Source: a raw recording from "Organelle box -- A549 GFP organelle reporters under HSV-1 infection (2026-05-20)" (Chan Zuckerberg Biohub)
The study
Live A549 human lung adenocarcinoma cells, each well carrying one GFP-tagged organelle marker, are filmed uninfected or with mCherry-tagged herpes simplex virus 1 added at MOI 3. For this marker there are 15 infected fields (well B3) and 9 uninfected fields (well A3).

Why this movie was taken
It is one recording of a collection pairing organelle reporters with virus and nuclear signals, and was not chosen for what it shows. Top left: GFP-LAMP1 (lysosome marker), a maximum projection that may not span the cells' whole depth. Top right: label-free phase reconstructed from brightfield, one plane. Bottom left: viral mCherry, which fills infected cells, one plane. Bottom right: Hoechst (DNA), one plane. Spinning-disk confocal, 0.349 µm per pixel; 8 frames at 0, 3, 6, 9, 12, 15, 18 and 21 h after virus was added. Fluorescence has fixed contrast and gamma 0.7; the brightest parts can saturate. No correction for bleaching, drift or focus. Cells can move, divide or detach unseen between frames. Fields of one well may overlap and are not independent replicates.

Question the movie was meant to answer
Do the LAMP1 signal, cell shape, nuclei and viral mCherry change over 21 h after virus is added, and if so when and in which cells?

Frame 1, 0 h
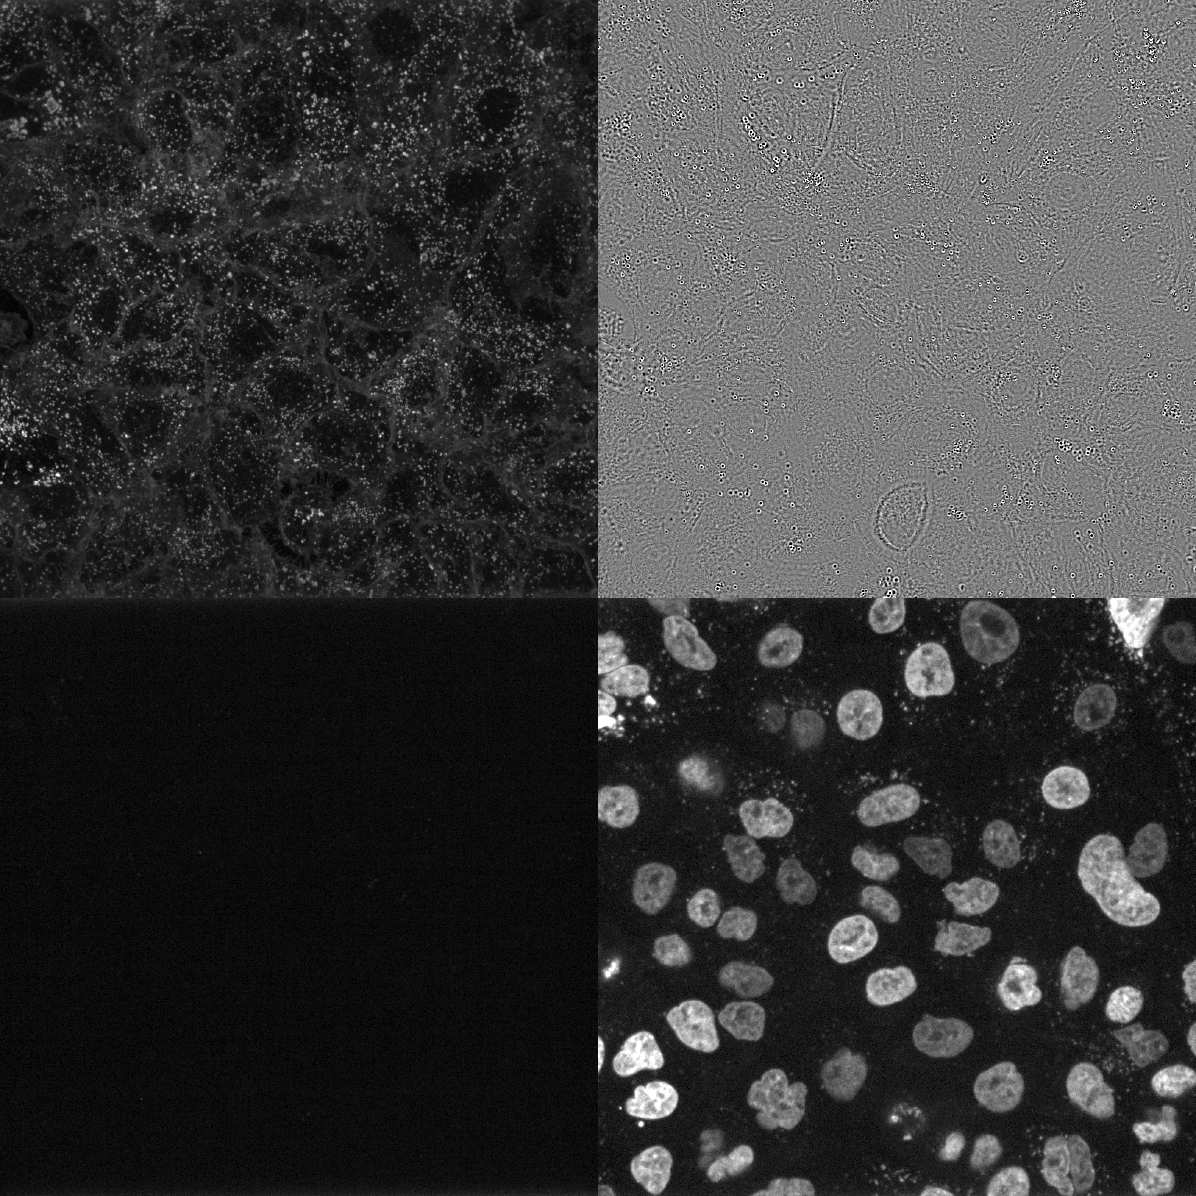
These A549 cells form a nearly continuous sheet of lung carcinoma epithelium at the moment HSV-1 is added. LAMP1 is a heavily glycosylated membrane protein of late endosomes and lysosomes, the acidic compartments that degrade endocytosed and autophagic cargo. In this frame, GFP-LAMP1 marks hundreds of separate puncta dispersed through the cytoplasm around dark nuclear areas. Fainter signal along cell borders probably reflects some reporter at the plasma membrane, which LAMP1 can visit during trafficking.

HSV-1 is known to deliver its genome into the nucleus, express genes there in a cascade, replicate its DNA in nuclear compartments and assemble capsids that later acquire envelopes from cytoplasmic membranes. The experiment asks whether lysosomes, nuclei and cell shape change as viral mCherry accumulates.

No cell yet shows mCherry above background, as expected before new viral protein is made; bound particles could be too dim to see. Most nuclei have textured chromatin with dark, nucleolus-like gaps, while their varied sizes, lobes and one giant nucleus fit an aneuploid tumour line. One rounded cell, tethered by retraction fibres, shows only scattered DNA clumps. It may be dying, or dividing with most chromosomes outside the imaged plane; either is too early for the virus to be the likely cause. Some of its bright Hoechst spots coincide with LAMP1 bodies, as small cytoplasmic Hoechst spots do across the sheet, so not every spot there is nuclear DNA.

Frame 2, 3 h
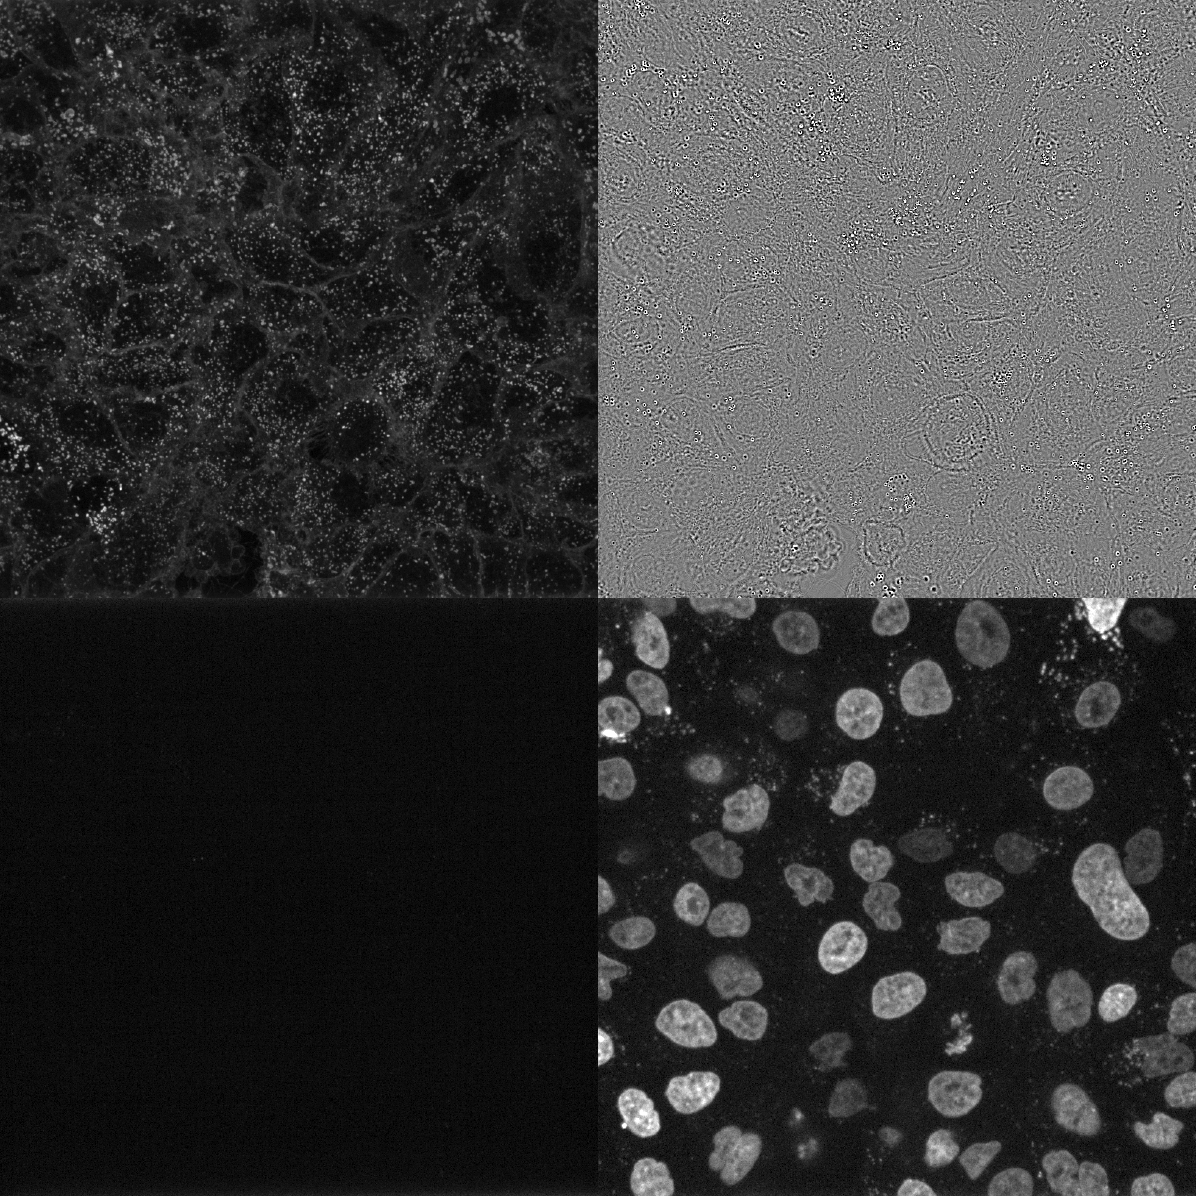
The A549 sheet is still behaving as a living epithelium: cells shift past one another, and one has probably entered mitosis. That cell has rounded up around irregular, condensed chromatin near where an intact nucleus lay at 0 h. The clumps fit an early or disordered mitosis, though early apoptosis cannot be excluded.

No cell has detectable viral mCherry. HSV-1 can begin immediate-early and early transcription by 3 h, so infection may be under way with the reporter still too scarce to see. LAMP1 puncta remain numerous and dispersed, giving no sign of sheet-wide lysosomal reorganization.

A few nuclei have smoother chromatin and weaker nucleolar gaps, but others keep theirs, and a focal shift could cause this. Some way from the site of the cell that was rounded at 0 h, a blebbing cell beside a gap in the sheet holds two separate DNA clumps. Blebbing accompanies both apoptosis and the end of mitosis, so death and a faulty division both fit; without mCherry, neither can be tied to the virus.

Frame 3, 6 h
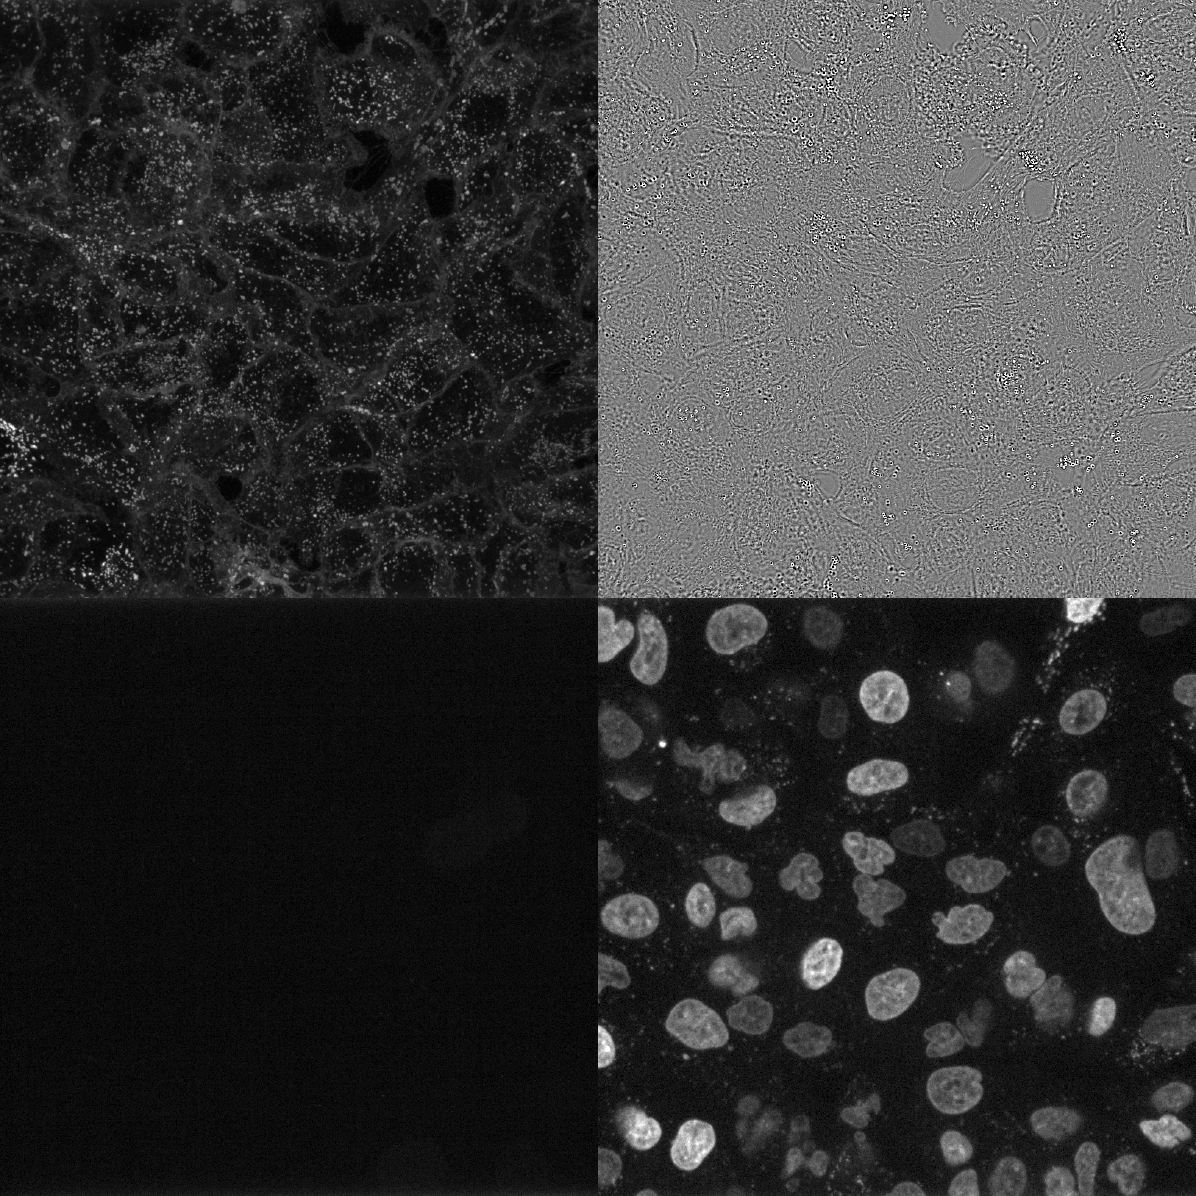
Viral gene expression has probably just become detectable. Very faint mCherry fills one elongated cell right of centre, and two still weaker patches lie at the lower edge; all are barely above background. Other cells may still be infected below detection, since the reporter must be made, fold and accumulate.

The 3 h rounded cell has probably divided: it has flattened, and two smaller adjacent nuclei lie where its condensed chromatin was, favouring mitosis over apoptosis. The blebbing cell's site near the lower gap is now covered and holds several small, smooth nuclear bodies, as a faulty mitosis could leave, which favours division over death there too.

Elsewhere the sheet has opened small gaps beside a contracted, beaded-edged cell with crowded LAMP1 puncta and a dim, perhaps raised nucleus. Lost adhesion, division or early infection could explain this, but it lacks detectable mCherry. Across the sheet, lysosomes remain dispersed, and most nuclei still show textured chromatin.

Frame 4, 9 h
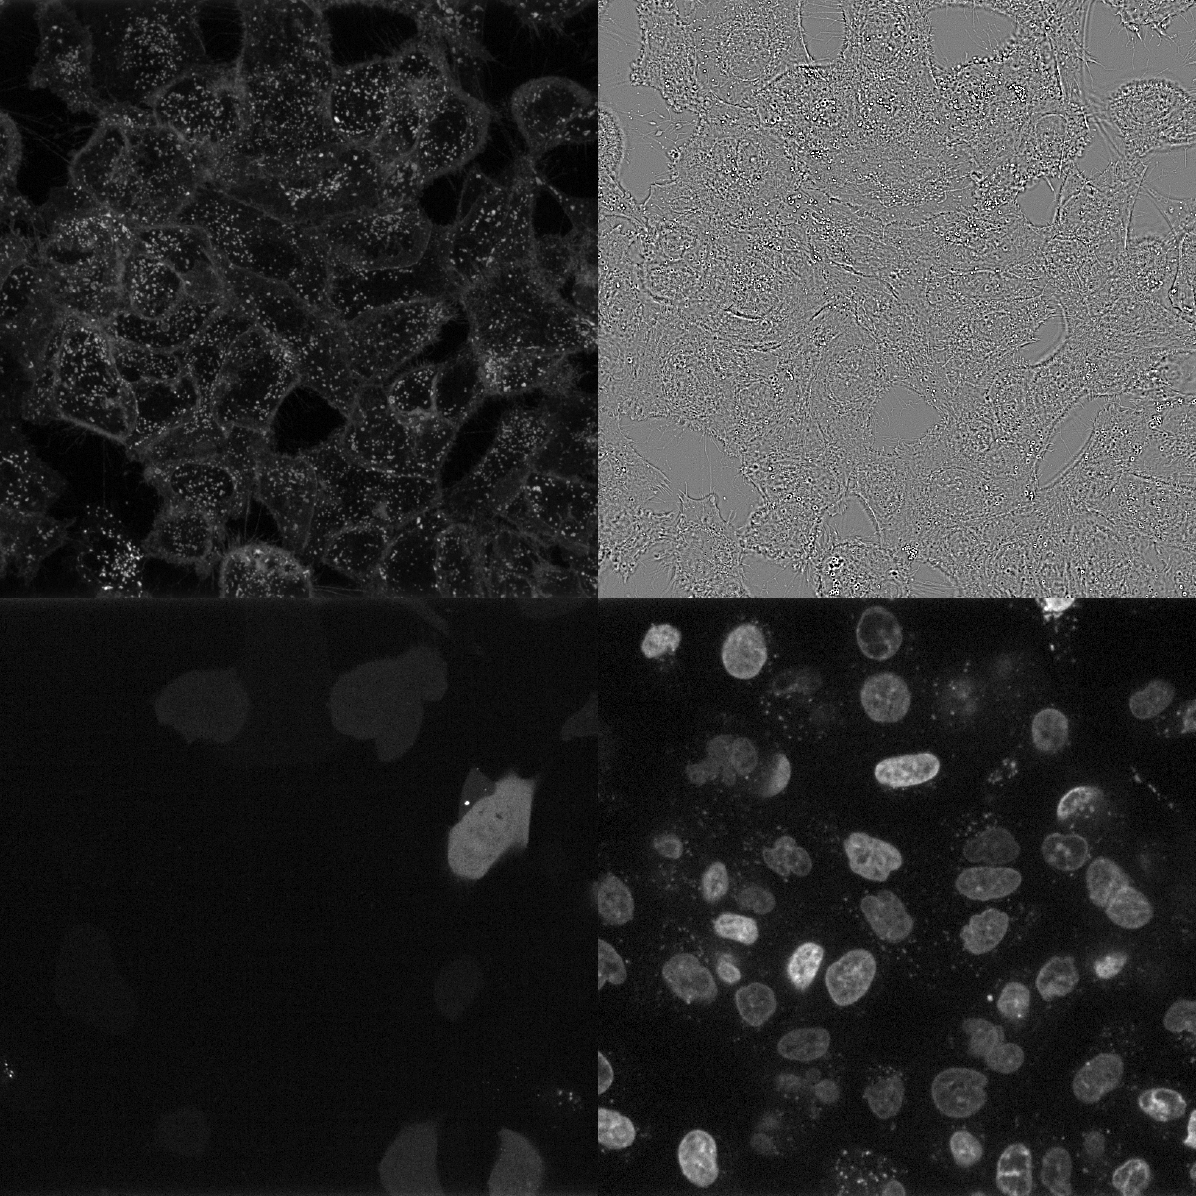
Viral gene expression has accelerated. The elongated cell that was barely detectable at 6 h is now filled with strong mCherry, both lower-edge patches have become clearly positive at roughly a third of its level or less, and several other cells show weaker signal. This staggered rise fits differences in genome delivery or the onset of expression, which varied by more than 3 h between cells even in a deliberately synchronized infection (PMC5671993); dim cells are not necessarily uninfected. Two cells, at the lower right and left edge, carry bright mCherry puncta with little or no diffuse signal.

The brightest cell's nucleus now has DNA concentrated at its rim and in internal clumps, as do nuclei in the lower-edge positive cells and one in a very faintly positive cell. In other HSV-1 infections, growing replication compartments displace host chromatin this way (PMC6832731), so that is probably happening here.

The beaded, contracted cell noted at 6 h occupies a site that is now mCherry-positive, strengthening early infection as an explanation. The sheet has opened wide gaps, about a tenth of the field, crossed by fine retraction fibres, but cells without visible mCherry border them too, so infection cannot be assigned as the sole cause. LAMP1 puncta remain mostly dispersed, including in the brightest cell, so lysosomes have not collapsed or collectively relocated.

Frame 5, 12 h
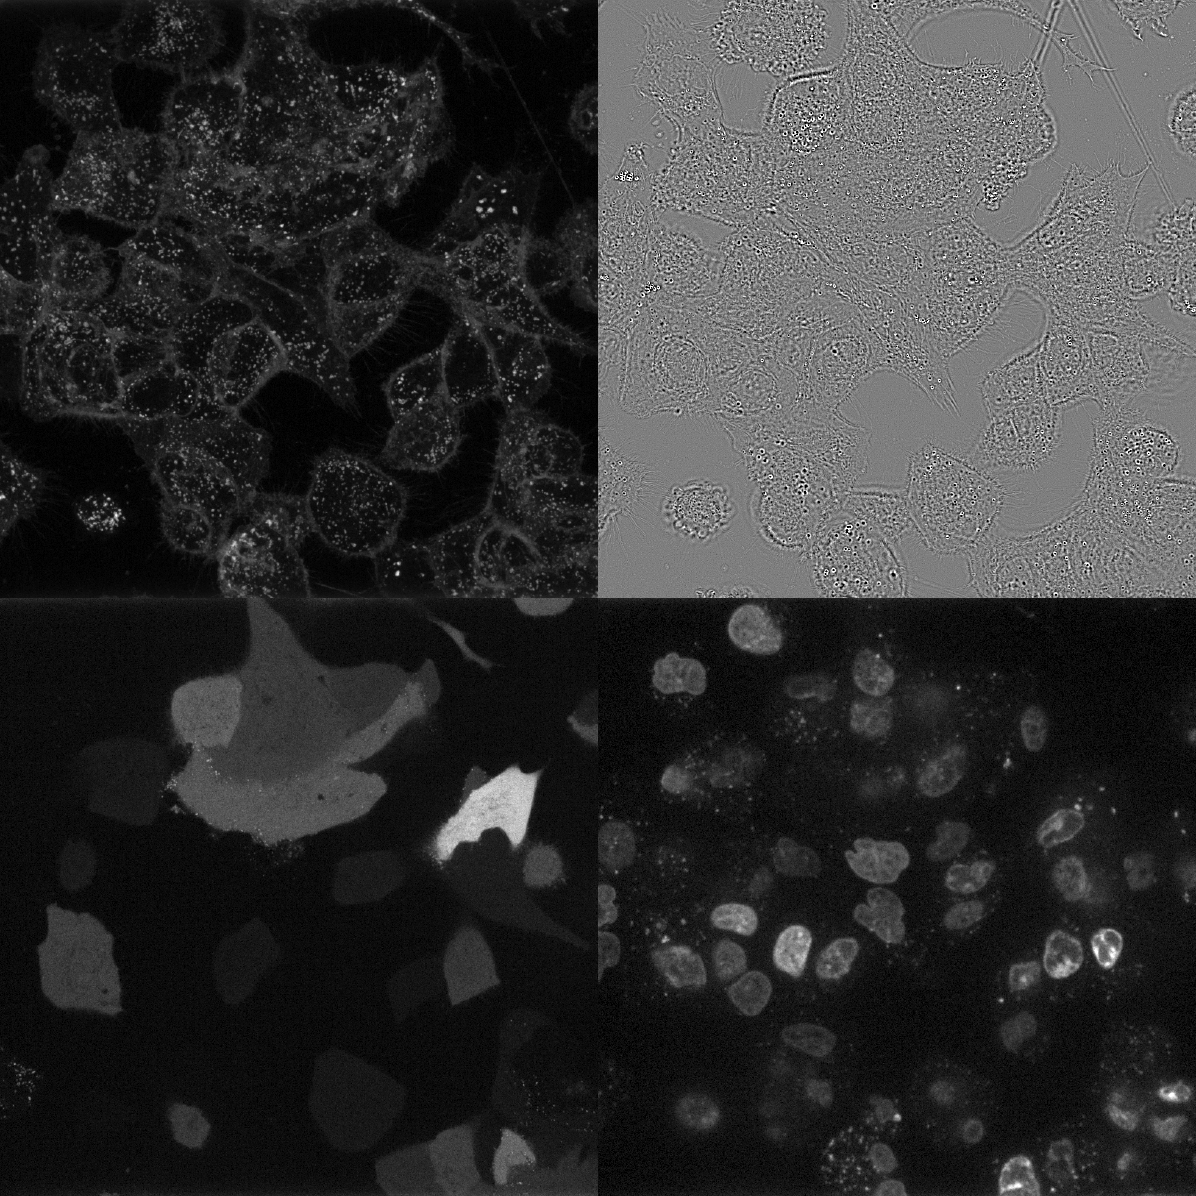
Viral gene expression is now widespread but uneven. The first strongly positive cell is brighter still, and many neighbours have become positive, including a group of broad cells above it. At MOI 3 these are probably mostly slow first-round infections, though spread from early producers is possible. Sharp mCherry steps between touching cells argue against their cytoplasms having freely mixed by fusion.

The lysosomal system now changes in some early-positive cells. The brightest cell, which had dispersed puncta at 9 h, contains a few large LAMP1 bodies in an otherwise depleted cytoplasm, and an early-positive cell at the lower edge looks similar. Endolysosomes may be fusing, swelling or clustering; most dimmer cells keep many small puncta.

Chromatin is still marginated in several infected nuclei, consistent with replication compartments. The sheet has retracted further, leaving wider gaps. One rounded, beaded cell with crowded LAMP1 at the lower left lacks visible mCherry, so rounding still does not reliably identify infection.

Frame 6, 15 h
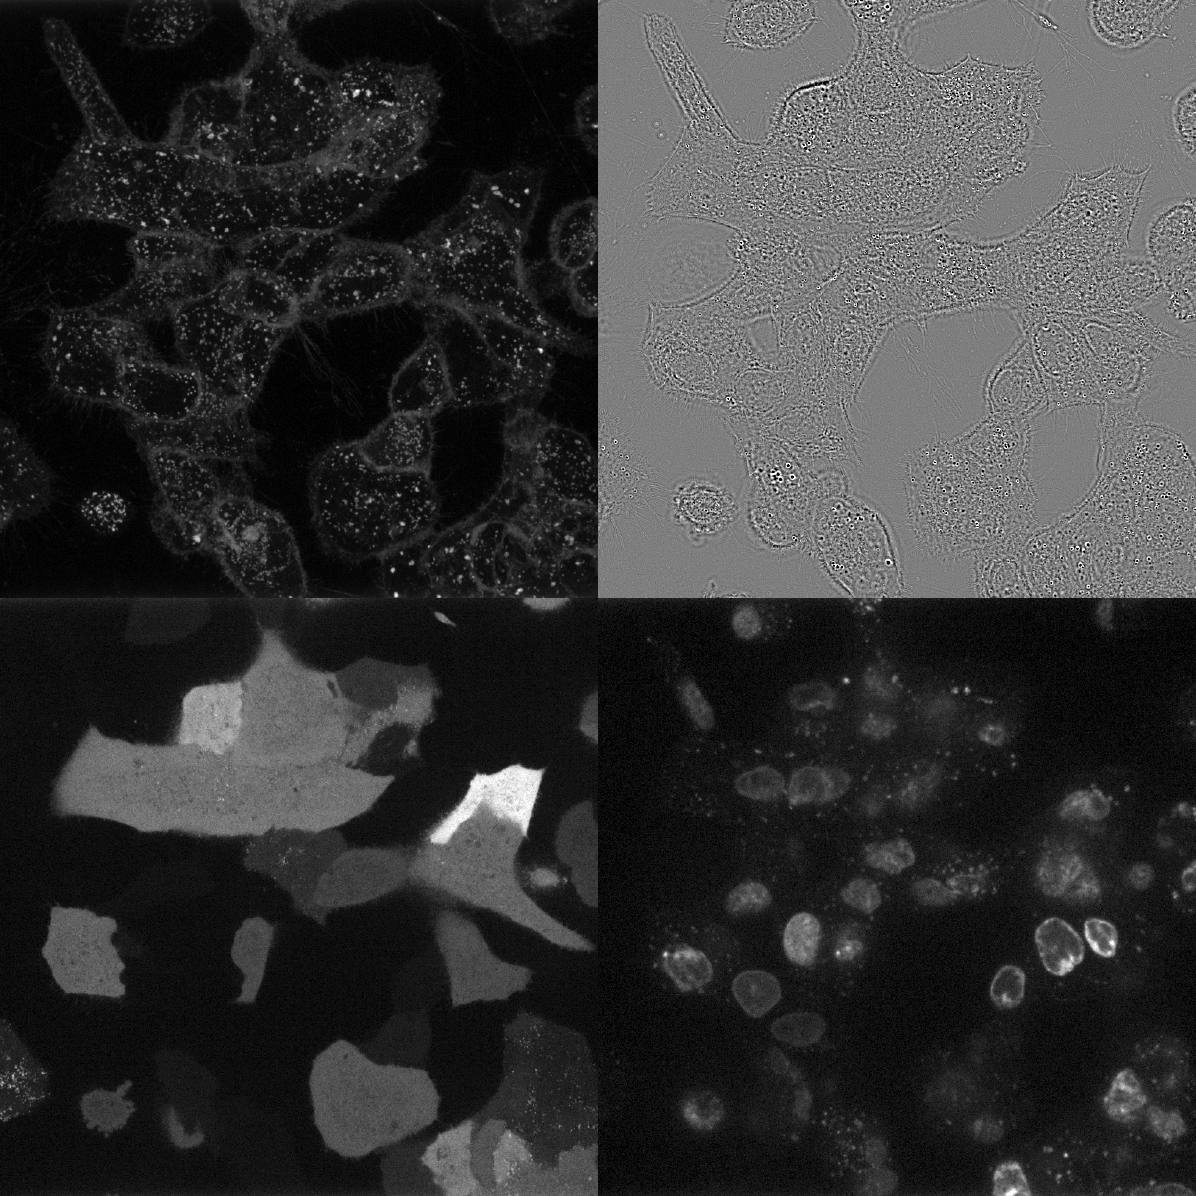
Infection is now deepening, with chromatin changes spreading faster than the reporter alone would show. Most positive cells carry more mCherry, and the rounded, beaded cell at lower left, negative at 12 h, is now positive, so its rounding probably reflected infection before the reporter became detectable.

More nuclei have smooth interiors with DNA pressed to the rim, including several in positive cells and two in the left-centre group with almost no visible mCherry. Expanding replication compartments probably explain this, which would mean some dim cells are already well advanced.

The lower of the two broad upper cells has probably fused with its dim neighbour. At 12 h they met at a sharp mCherry step; now one even cytoplasm about 115 µm long covers both territories, with no internal step or LAMP1-marked border, and nuclei lie in a row along it. Mutations in four HSV-1 genes are known to make neighbouring cells fuse (PMC5962101), though this virus's genotype is not given, and one cell sliding over the other could look similar. The upper broad cell has reached nearly the same mCherry but keeps a fine boundary, so independent catch-up fits there.

LAMP1 puncta look sparser and coarser in many cells, consistent with endolysosome clustering or fusion. The brightest cell keeps its few large bodies; the many small puncta just below them belong to its neighbour. The sheet has retracted into cords that cover about two-thirds of the field.

